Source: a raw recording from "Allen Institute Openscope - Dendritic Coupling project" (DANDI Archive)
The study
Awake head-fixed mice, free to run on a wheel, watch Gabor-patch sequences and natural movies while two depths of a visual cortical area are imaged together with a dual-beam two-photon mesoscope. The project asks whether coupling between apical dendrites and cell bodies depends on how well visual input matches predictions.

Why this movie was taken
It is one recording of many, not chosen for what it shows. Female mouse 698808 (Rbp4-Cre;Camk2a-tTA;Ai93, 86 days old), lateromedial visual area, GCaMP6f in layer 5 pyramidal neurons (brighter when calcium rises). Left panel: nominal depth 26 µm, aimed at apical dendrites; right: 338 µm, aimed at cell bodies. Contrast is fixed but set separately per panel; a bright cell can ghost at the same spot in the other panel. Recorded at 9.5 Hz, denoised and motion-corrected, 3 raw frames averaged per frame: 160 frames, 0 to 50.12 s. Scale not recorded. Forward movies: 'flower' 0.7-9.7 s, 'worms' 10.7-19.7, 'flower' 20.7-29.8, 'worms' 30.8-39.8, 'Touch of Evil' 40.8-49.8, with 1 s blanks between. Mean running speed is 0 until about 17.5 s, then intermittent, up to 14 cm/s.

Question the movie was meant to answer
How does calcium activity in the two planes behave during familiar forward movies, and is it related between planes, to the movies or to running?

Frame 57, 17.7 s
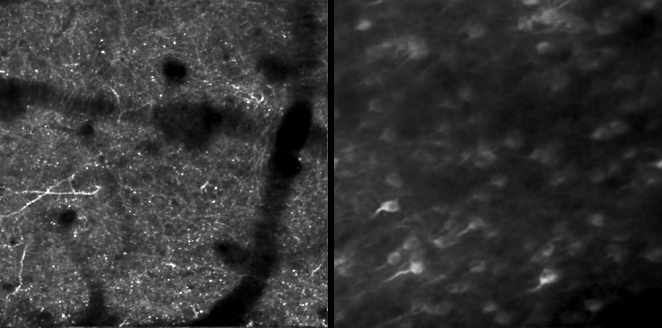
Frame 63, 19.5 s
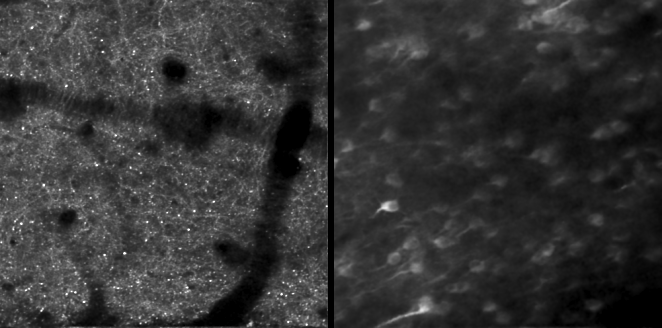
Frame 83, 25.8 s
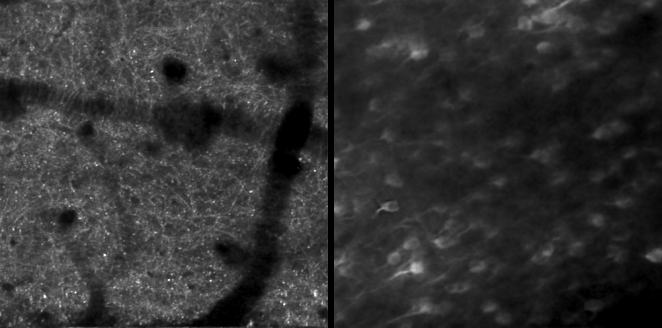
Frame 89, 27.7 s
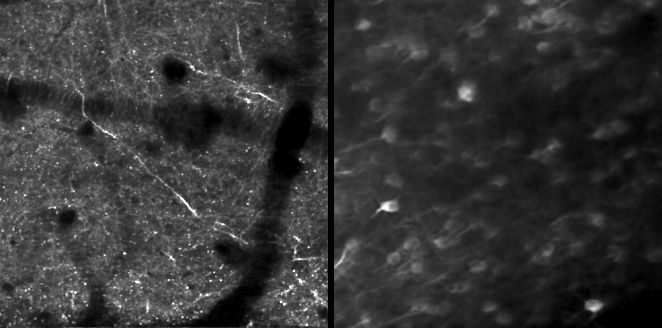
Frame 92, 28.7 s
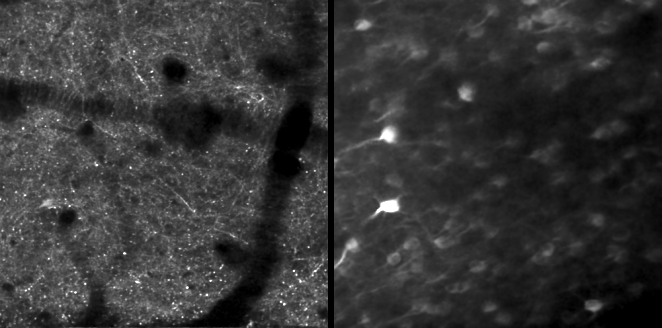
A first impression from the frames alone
A deep soma and a layer 1 group load together twice, both times 7.0 s into worms. Seen: the margin soma starts to load with the crossing neurites at 17.7 s and does so again at 37.8 s, and it is dark in the views between. Both events fall 7.0 s into the worms movie, and the crossing group is absent about 7 s into Touch of Evil. Inference: this may be a soma-tuft pair or two elements sharing drive, tuned to a moment of that movie. Two showings cannot exclude chance, and the state of the mouse may also have been similar.

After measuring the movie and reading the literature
Deep cell and surface dendrites fire together twice
In a mouse watching short films, one deep nerve cell and a set of thin branches near the brain surface lit up strongly together in two of two showings of one film, each time about 7 seconds in, but two showings show neither that the film caused it nor that the two belong to one cell.

The tests that would decide the interpretation could not be run. The excerpt is 480 of 37455 raw frames and contains two worms showings, there is no pupil trace, and two planes do not allow a trunk to be followed. What follows is an observation confirmed and a cause left open.

Seen: thin layer 1 branches brighten at 17.7 s and again at 37.8 s, and a soma cut by the right margin of the deep plane brightens about twelvefold at the same two moments and at no other. That is 2 of 2 worms showings, 0 of 2 flower, 0 of 1 Touch of Evil. Searched over all other frames, the first branch pattern is best matched by the second (0.81). Motion, saturation and repeated frames do not explain it, and crosstalk cannot link points 240 px apart.

The branch group probably belongs mostly to one tuft. Five branches correlate at 0.92-0.98, and since two selected events drive that figure I removed them: 10 of 10 pairs still co-vary, at 0.34-0.65. Tracing studies report 0.92 within one tuft.

Whether the margin soma is its cell body is close to even. It is the best of 117 deep clusters and 0 of 150 time shifts did as well; of 11 deep elements active at the first event, it alone returns at full size. But on raw traces soma (212,278) matches equally well, and outside the events soma (318,180) matches as well as it does. The supporting geometry is weak (p 0.04, 0.04, 0.13). Shared drive remains a serious rival.

Film locking is weaker than the 7.0 s coincidence suggests. The phases do agree within 0.1-0.2 s, and deep clusters repeat in 13 of 28 between worms showings against 3.2 expected. Yet deep clusters also align between worms and flower (10 of 28), and tuft-like clusters do so in 2 of 2, against 2 of 4 between worms showings. Another branch set fires at 4.7 s and then 7.7 s. Layer 1 activity rises broadly before both events, near running, although many running bins lack both partners. The same mouse 25 days later shows no such repeat in layer 1, and 0 of 2 other mice burst at that moment.

Averaging three raw frames and denoising could shape onset order, so I make no claim that the tuft leads. They could not create the two events. Selection of one pair from many could create the apparent locking.

The nearest opened paper is PMC6974354, which shows tuft-soma coupling in traced V1 cells. PMC8397750 shows sparse timed episodes in natural movies. What is left as new is one unproven example combining them. Aligning both traces to every worms showing in the session would settle it.

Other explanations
1. Separate cells sharing a drive, about 35-40%. For: (212,278) peaks 17.7 s and weakly 37.5 s (5.9, then 0.73), (318,180) 18.0 and 38.5 s, (82,268) 17.3 and 37.2 s among other events. Against: only the margin soma gives full-size events within a frame both times and nowhere else.

2. Unrelated partners coinciding, about 15%. For: two events, many candidates (41 branch clusters, 117 deep clusters). Against: 0 of 150 shifts match as well.

3. Timing relative to the film is chance or a slow state rhythm, about 60% (complement of C, separate from the pairing question). For: alignment also occurs across different films; layer 1 activity rises broadly from about 15.5 s and again near 35 s; both events fall in running bins. Against: many running bins of equal or higher speed lack both partners. Pupil not available.

4. Artefact of crosstalk, motion, repeated or saturated frames: under 3%. Crosstalk exists in the data (zero-offset peak) but cannot link points 240 px apart.

5. A salient film moment that drives every mouse: under 5%. The two other mice are at the 39th-72nd activity percentile then.

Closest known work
PMC6974354 (opened, passages), nearest: V1 layer 5 soma, trunk and tuft of single labelled neurons. Same: correlated tuft branches (mean r 0.92) coupled to the soma, coupling unaffected by running or visual stimulation. Differs: identity known by tracing; gratings and darkness; V1. Left as new here: only an unproven example during a natural movie in the lateromedial area.

PMC8397750 (opened, passages): V1 layer 2/3 cells give sparse, precisely timed episodes in a repeated natural movie, with gain varying across weeks. Same: sparse event at one film moment. Differs: 30 trials per session, layer 2/3 somata, no tufts.

PMC8376248 (opened, passages): layer 2/3 ensembles recur across days. Differs: no tuft plane.

PMC10860604 and PMC10192216 (opened, passages): same programme and mouse lines; somata and dendrites in separate recordings.

PMC13537764 (not opened, abstract only): frontal layer 5 tufts versus somata in a task.

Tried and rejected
Whole-frame correlation between showings was dominated by slow state changes; in the deep plane the worms-worms diagonal ranked only 8 of 29 shifts. Counting single elements gave 15 of 40 in layer 1, but these include many branches of one tuft; collapsed to clusters it is 2 of 4. The branch pattern was not found in rec_15985753 after allowing for a field shift of about 17-22 px by 7-10 px, but depth differs (20 versus 26 µm), so absence proves little. In that movie worms repeats align no better than shifts in layer 1 (4 of 28, null 4.1) and 7 of 31 in the deep plane (null 3.8, max 7). The displacement vote looked strong against time shifts and weakened under position permutation. The second branch set (15.4, 38.5 s) has no matching soma (best r 0.50).

Processing: 3 raw frames are averaged, so order within 0.315 s is not resolved. The authors' denoising may share signal between neighbouring frames and blur onsets, but cannot make two events 20 s apart or join points 240 px apart. The two planes are two depths, not a projection. The excerpt is 480 of 37455 raw frames; choosing this pair from many after viewing can produce apparent film locking.

